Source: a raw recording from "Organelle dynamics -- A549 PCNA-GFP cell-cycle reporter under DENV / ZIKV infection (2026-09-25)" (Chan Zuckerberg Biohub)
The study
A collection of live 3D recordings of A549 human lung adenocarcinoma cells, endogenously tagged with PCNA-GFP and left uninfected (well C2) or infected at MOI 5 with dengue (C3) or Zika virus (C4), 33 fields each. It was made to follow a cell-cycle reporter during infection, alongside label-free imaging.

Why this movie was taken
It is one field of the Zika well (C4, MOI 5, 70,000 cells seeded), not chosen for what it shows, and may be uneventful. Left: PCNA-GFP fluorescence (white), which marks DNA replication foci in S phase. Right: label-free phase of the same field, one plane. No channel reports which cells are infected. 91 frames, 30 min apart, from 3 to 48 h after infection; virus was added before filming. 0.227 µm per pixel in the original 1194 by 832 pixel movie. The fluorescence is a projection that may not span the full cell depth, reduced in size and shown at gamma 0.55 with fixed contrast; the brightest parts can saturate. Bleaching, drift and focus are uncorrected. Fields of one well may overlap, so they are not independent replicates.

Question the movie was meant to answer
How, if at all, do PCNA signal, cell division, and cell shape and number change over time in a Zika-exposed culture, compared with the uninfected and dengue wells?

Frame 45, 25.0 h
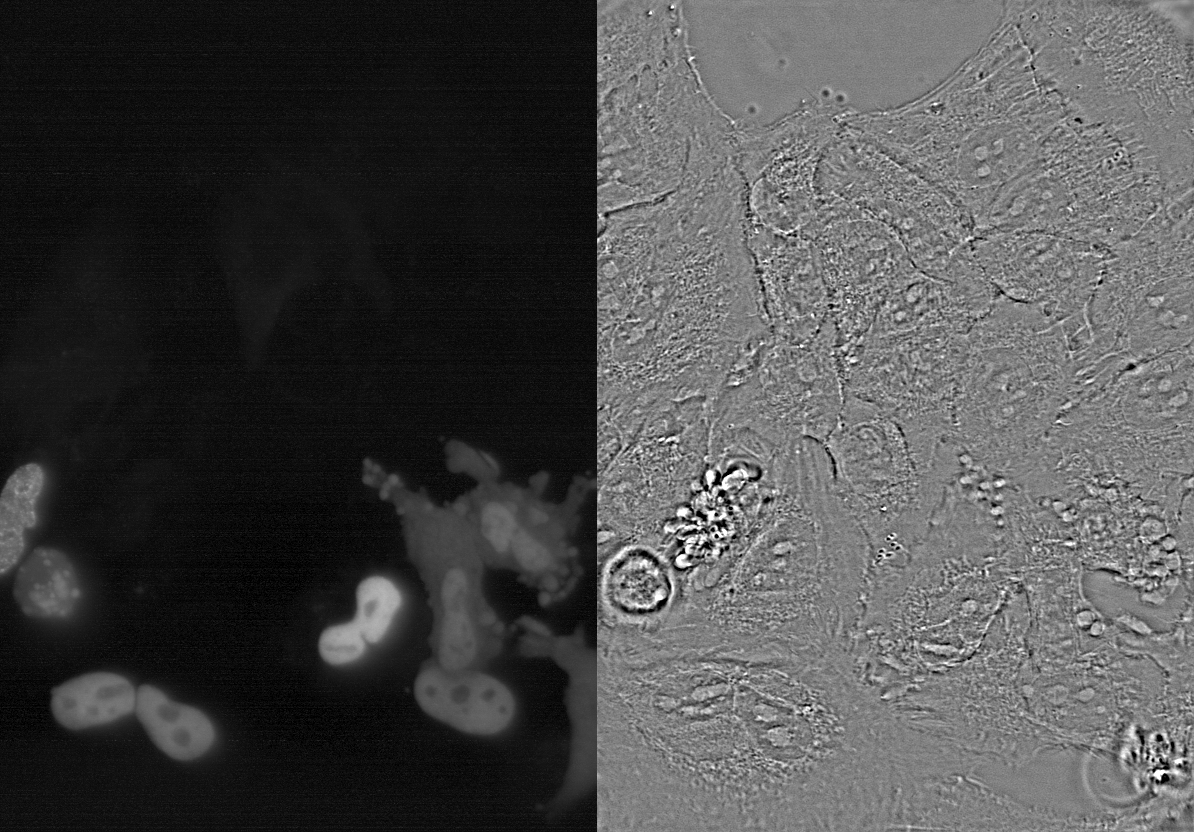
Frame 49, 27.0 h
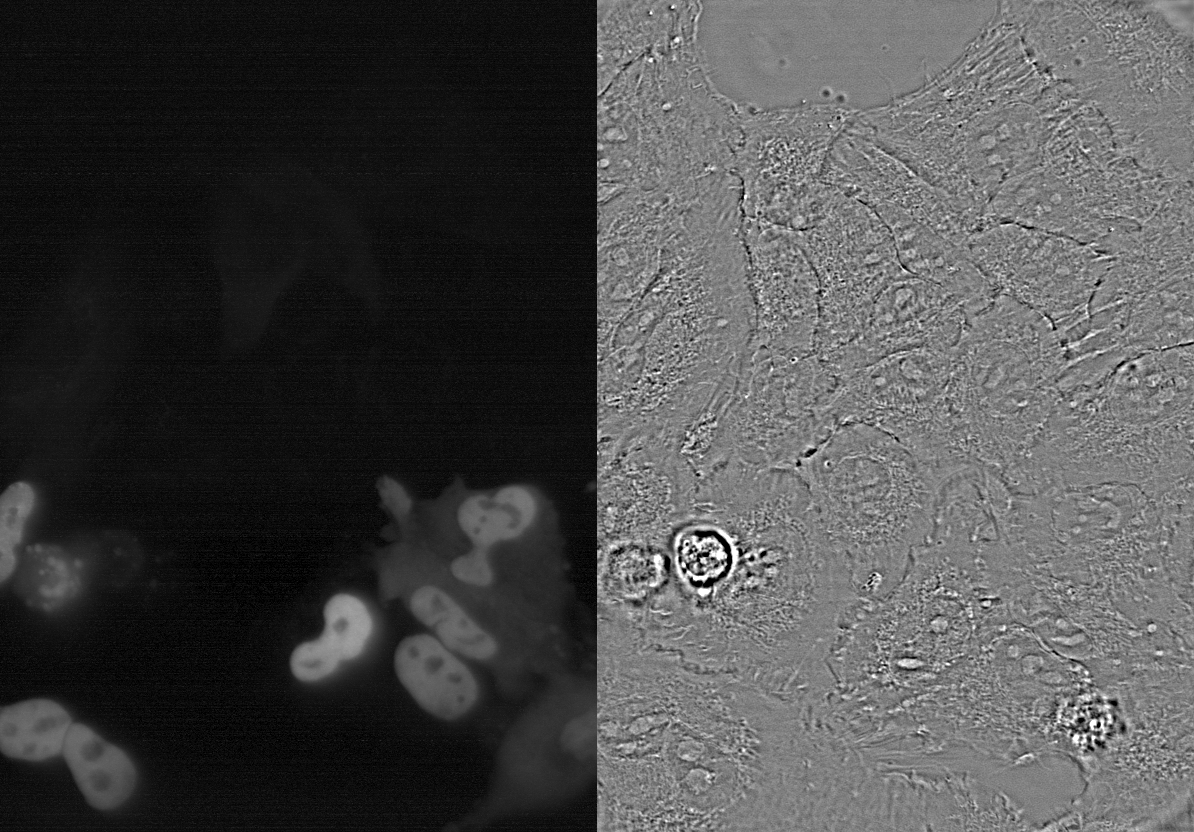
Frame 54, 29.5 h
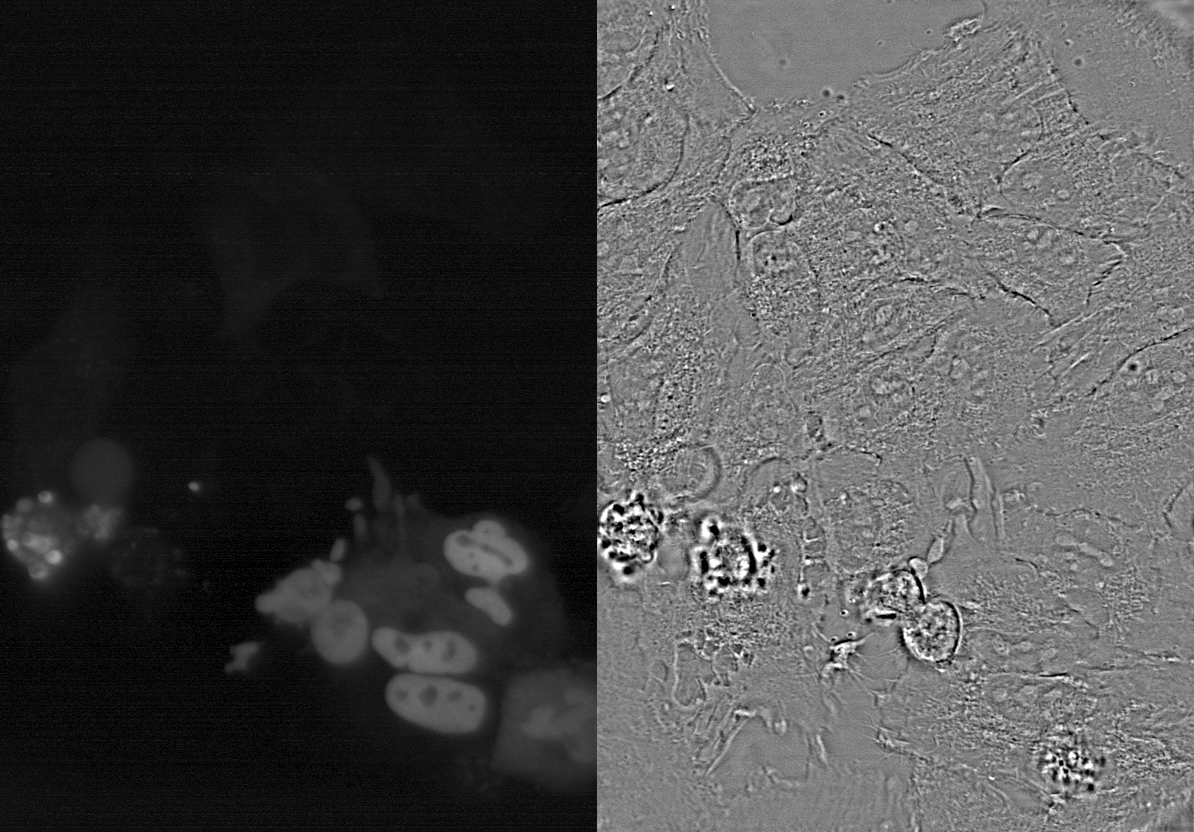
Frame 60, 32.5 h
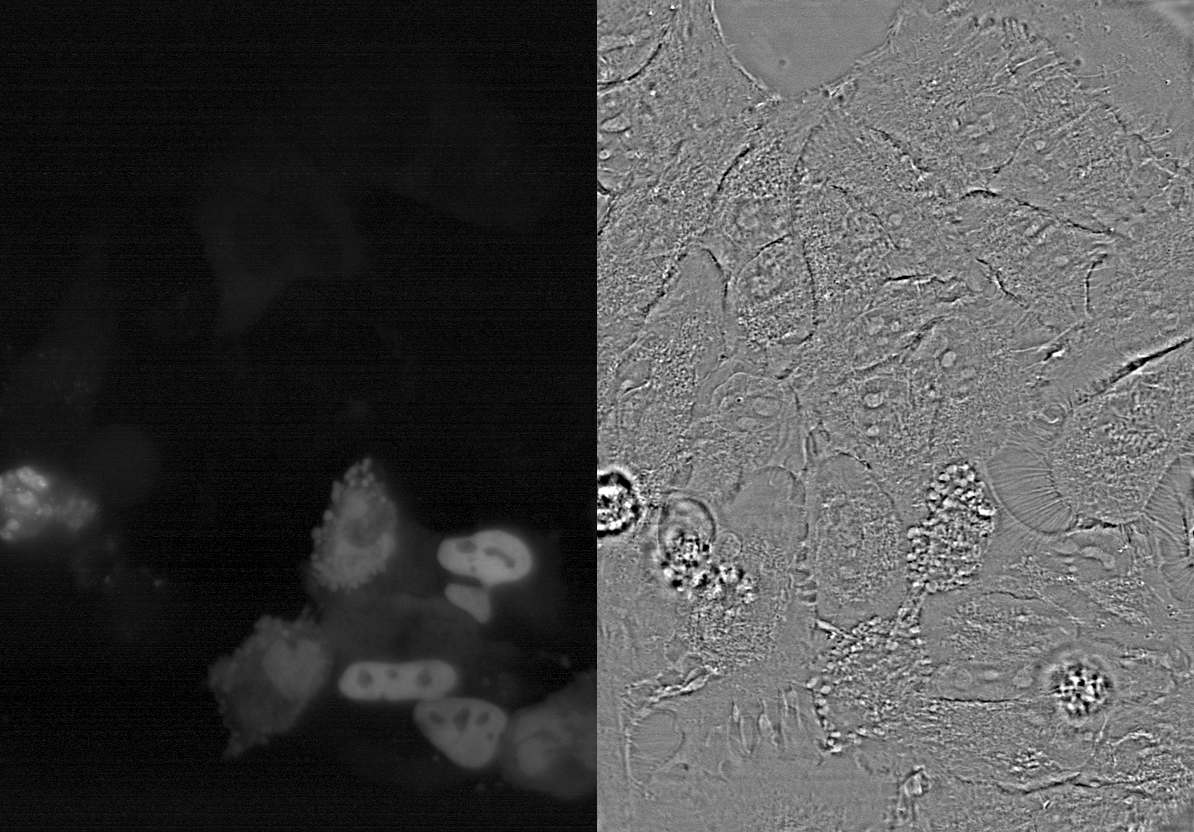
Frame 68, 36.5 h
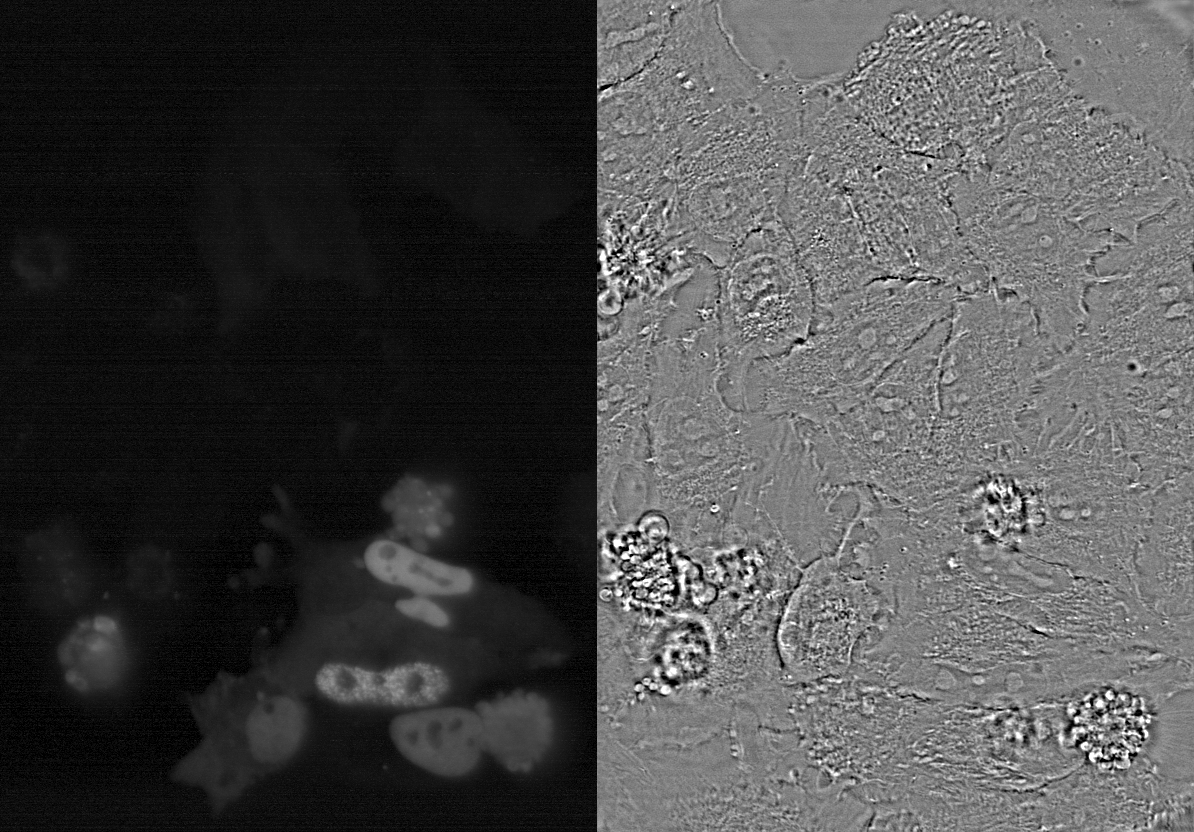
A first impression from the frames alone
One cell divides without fully rounding, and both its daughters fail; its near-synchronous neighbour rounds fully and its daughters cycle. Frames: at 24.5 h the neighbour is a smooth sphere with PCNA-GFP spread through it. The lobed-nucleus cell, with PCNA already dispersed at 28.0-28.5 h, stays a triangle stretched between anchored corners, with a dark bar that is probably its metaphase plate, and divides from that shape. Both its daughters later bleb and round up, probably dying (by 35 and 38.5 h). Both daughters of the rounded cell reach S phase. Established knowledge: poor adhesion release or rounding in mitosis can impair spindle assembly and chromosome segregation. Inference: adhesion disassembly or cortical stiffening may already have been faulty at mitotic entry, linking the daughters' deaths to the mother's mitosis. This is one pair of cells. The triangle could be a brief stage, since the plate is seen for only 2 frames.

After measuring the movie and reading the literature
A slow-rounding dividing cell, not one failing
A dividing cell in a Zika-exposed culture that seemed unable to round up was nearly round half an hour later, and in the six divisions followed here (four in Zika-exposed, two in uninfected fields) an angular mother usually had surviving daughters.

Tests first: the check that the cell fails to round came out against the claim, and the tests for infection, adhesion and large-scale survival cannot be run on these movies.

Cells flatten between divisions and normally pull in and round up when they divide. The first reader saw one cell in a Zika-exposed culture divide as a stretched triangle and lose both daughters, while its neighbour rounded fully and had daughters that went on to copy their DNA.

The fates are real. The neighbour is a clean sphere at 24.5 h (circularity about 1.0), and both its daughters show replication foci, from 35 and 38.5 h. Both of the other cell's daughters bleb and collapse, by 35 and 38.5 h.

The shape contrast is mostly timing. The triangle at 28.5 h has circularity 0.82-0.85, but at 29.0 h, still before separation, the cell is a near-sphere with a plate and retraction fibres (0.96), only slightly less round than the neighbour. It was caught while rounding; the neighbour was caught in one mitotic frame, so its intermediate shapes are unseen. The projection did not create the shapes, because the phase panel shows them too, but height is unknown. The nuclear fragment in this pair belongs to the rounded neighbour's daughter.

Angular mitoses occur in all three uninfected movies opened. In one, a half-moon cell (0.46-0.49) and its neighbour gave four intact daughters, one entering S phase. Across six mothers with followed daughters, the three whose only recorded shape was angular or elongated had surviving daughters. Of the three that reached a sphere or near-sphere, one had surviving and two had dying daughters. This runs opposite to the claim but is no rule: two of the three angular cells may be in anaphase, when elongation is normal, and two are uninfected.

One weak lead goes partly against a dull reading. Both mothers with dying daughters took three frames with dispersed PCNA and went from angular to round; the four with surviving daughters took about one. Slow mitosis or slow rounding could mark cells in trouble, and prolonged mitosis is known to arrest daughters through 53BP1, USP28 and p53 (PMC4946878). But the comparison was made after seeing the fates, and infection could cause both.

The best explanation is staged rounding sampled every half hour. Virus-related death is the likeliest cause of the daughters' fate, but that is inferred: no channel marks infection. The nearest opened paper, on Zika-infected neural progenitors (PMC5180086), already reports death of progeny after division. Nothing established here is new.

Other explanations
1. Failed adhesion release or rounding at mitotic entry kills the daughters (first reader): about 6%. For: a real triangle, established biology, and both mothers with dying daughters passed through an angular stage. Against: both then rounded; uninfected angular mitosis with surviving daughters. Needs paxillin or integrin stains, not available.
2. Slow mitosis, rather than shape, marks daughters that die: about 25% as a contributing factor, post hoc. For: PCNA dispersed in 3 frames in 2 of 2 mothers whose daughters died, about 1 frame in 4 of 4 whose daughters lived. Against: six divisions, chosen after fates were seen, 30 min sampling; both slow ones are Zika-exposed and 2 of 4 fast ones uninfected, so infection confounds it. A third slow mother (C_4_0108, 64-66 or longer) had one daughter alive, vacuolated and with no S foci at frame 91; the other was not followed.
3. Infection kills the daughters irrespective of mitosis: about 60%. For: corpses build up in Zika fields and are rare in uninfected ones by eye, not counted; a cell entering at the right edge by frame 45 also blebs at about frames 67-70. Against: no infection marker.
4. Chance difference between two cells, possibly sisters: not excluded. Rivals 2 to 4 can overlap.

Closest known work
Nearest: PMC5180086 (opened in passages). Live imaging of Zika-infected neural progenitors shows laggards, micronuclei, multipolar spindles and progeny death, including bipolar division followed by death in interphase. Same: daughters die after an apparently completed division; a nuclear fragment. Differs: neural progenitors with a chromatin marker, at least 500 mitoses per condition; the passages read do not deal with rounding. Left as new here: nothing established; only the untested duration lead in A549.
PMC9106588 (opened in passages): stabilised kindlin blocks rounding and causes spindle defects, death or aneuploidy. It is the mechanism the reader proposed, but in engineered, persistently flat mitoses; our cell rounded.
PMC4946878 (opened in passages): 53BP1-USP28-p53 arrest after prolonged mitosis; a lead for rival 2, not tested.
Abstracts only: PMC5303270 and PMC5133962, Zika effects on centriolar foci and spindle positioning, and p53 activation; PMC7614879, PMC10104879, PMC7423972, mitotic rounding and adhesion in general.

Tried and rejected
Tests the claim needs: (1) does the cell fail to round? Run; came out against (frame 53). (2) Are angular mitoses absent from uninfected wells? Run; came out against (3 of 3 uninfected movies), by eye except three measured shapes in C_2_0274, one cut by the edge. (3) Does shape relate to daughter survival? Only 6 mothers; no support, not conclusive. (4) Scoring in all 33 fields per well, 3D height, viral antigen and adhesion stains: cannot be run here.
PCNA level at hand-placed points, nucleus against cytoplasm, overlaps between dying and surviving lower daughters at frame 60 (108/33 against 103/24); at frame 56 the dying one is low (111/79), but the stages are not matched. Not pursued.
Artefacts: projection and sampling. A 2D projection cannot show height, so a cell round in outline could be flat and the reverse; but the label-free phase shows the same triangle and near-sphere, so projection did not create them. Gamma and cut-off barely change circularity where cells do not merge. The 30 min excerpting is the main cause of the apparent contrast: the neighbour was caught in 1 mitotic frame, so its intermediate shapes are unseen.
A check montages had poor contrast. Pictures of checks were not shown because the picture limit was reached, so they support nothing.

